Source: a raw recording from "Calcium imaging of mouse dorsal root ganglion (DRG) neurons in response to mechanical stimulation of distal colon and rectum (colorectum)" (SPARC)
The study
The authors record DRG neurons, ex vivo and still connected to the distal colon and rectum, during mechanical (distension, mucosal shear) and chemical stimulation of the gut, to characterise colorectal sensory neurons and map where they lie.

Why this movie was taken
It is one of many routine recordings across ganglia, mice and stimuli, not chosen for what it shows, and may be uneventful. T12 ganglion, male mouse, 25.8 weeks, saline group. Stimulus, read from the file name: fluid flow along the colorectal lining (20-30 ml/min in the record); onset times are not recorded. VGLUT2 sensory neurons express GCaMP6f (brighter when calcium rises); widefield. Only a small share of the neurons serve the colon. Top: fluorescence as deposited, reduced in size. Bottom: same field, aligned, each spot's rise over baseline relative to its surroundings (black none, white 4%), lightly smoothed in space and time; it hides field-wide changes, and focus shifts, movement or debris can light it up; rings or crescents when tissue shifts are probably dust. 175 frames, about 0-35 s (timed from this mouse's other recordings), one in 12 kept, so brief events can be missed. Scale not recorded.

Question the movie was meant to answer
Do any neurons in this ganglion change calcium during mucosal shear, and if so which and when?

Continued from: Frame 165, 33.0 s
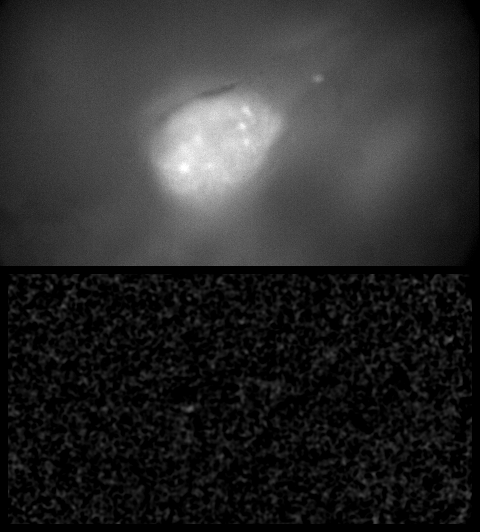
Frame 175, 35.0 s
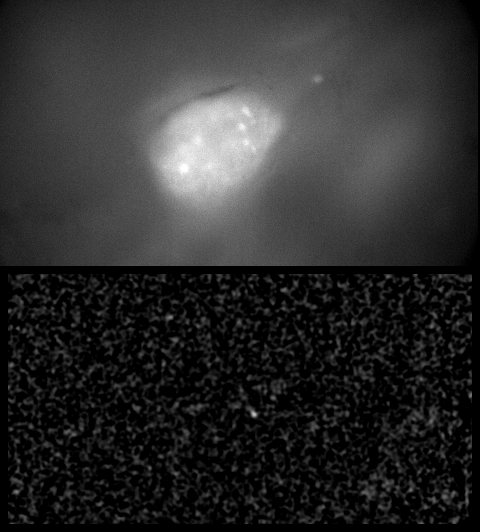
The second neuron, beside the bright cluster, starts another burst just as the recording ends. At 34.4 s its soma is at baseline, at 34.6 s it may begin to rise, and at 34.8 and 35.0 s it stands about 4.5-5% above its surroundings, with a matching small point in the raw fluorescence at the position of every earlier burst. Two successive samples at that height, with the same abrupt onset, fit spikes opening calcium channels in the soma. No decay can be seen, but the position and size leave little doubt. It follows the longest pause yet, about nine seconds, consistent with irregular firing.

The mid-ganglion crescent fades without becoming a soma-like transient, which again suits movement or dust.

Over 35 s, one neuron shows convincing calcium rises beginning near 1.4, 5.4, 8.2 (with a second step at 9.1), 15.1, 19.1, 25.7 and 34.7 s. A spot at the ganglion's edge may be a second, weaker cell. The first rise came before the ganglion was pulled at 4.6 s. A cell at the same position also fires irregularly, about every three to four seconds, in a distension recording of this ganglion, starting before the tissue there moves. Ongoing spontaneous firing is therefore likelier than a response to shear, although flow could still modify it.

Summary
Sensory neurons in the T12 ganglion report firing when spikes invade the soma, open voltage-gated calcium channels and load GCaMP6f with calcium. Pumps and intracellular stores then restore rest. Over 35 s, one compact soma beside the bright cluster did this repeatedly while the ganglion around it stayed mostly quiet. Its calcium rose near 1.4, 5.4, 8.2, 15.1, 19.1, 25.7 and 34.7 s. Most rises peaked within a few hundred milliseconds at about 5-7% above its surroundings and decayed with a time constant near one second, as expected for a few spikes. The largest, about 10%, came when a second burst at 9.1 s added to the one at 8.2 s. The last was cut off before it decayed. A weaker spot at the ganglion's edge brightened in one place near 23.3, 24.5 and 31.3 s and may be a second cell. The ganglion was pulled by about 3% of its length at 4.6-4.8 s, eased partly near 6 s and was back by 10.7 s. A passing shadow at 22.5-23.9 s and a field-wide dimming at 31.6-32.2 s were not calcium. Signals near the brightest soma and in the upper middle stay uncertain. Spike firing itself is inferred, not recorded.

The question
The movie answers this partly. Yes, at least one neuron changes calcium: the cell beside the bright cluster, at the seven times above. Each rise returns to the same place and is present in the raw fluorescence while neighbours keep their contrast. No other neuron responds convincingly, though deep cells, single spikes and brief events between samples could be missed. Whether shear caused the activity is not shown, and there are reasons to doubt it. The pull at 4.6 s probably marks the start of the stimulus, since another shear and a distension recording from this ganglion also first shift close to then, but no flow signal confirms it. The cell fired once before that pull, and a cell at the same position fires about ten times in 35 s in another distension recording, starting before the tissue there moves. The cell is best read as spontaneously active. It could still be a colonic afferent whose firing flow changes, but its few bursts show no clear change.

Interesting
1. The active neuron's bouts begin about 4, 3, 7, 4, 7 and 9 s apart. Intrinsic spontaneous spiking is the simplest pacemaker, given similar bouts during distension and before the tissue moves; gut contractions or uneven flow are alternatives. I am sure of the bouts and fairly confident that they do not need shear. Recording flow, gut movement and every frame together, with flow-free periods and nerve block between gut and ganglion, would test this.

2. The brightest somata show no convincing calcium transients, whereas the active soma is barely visible at rest. High GCaMP6f expression, raised resting calcium or poor health could explain the steady brightness. I am confident of the contrast only. Depolarising with potassium, ratiometric calcium imaging and viability dyes would separate these explanations.

3. The ganglion is pulled at 4.6 s and makes a small step at 26.7 s, and the other shear recording from this ganglion also has abrupt disturbances near both times. These could be flow switching on and off and transmitting force along the nerve. My confidence is moderate for onset and low for the end. A flow or pressure trace recorded with the images would decide, and would let the cell's firing be compared with flow on and off.

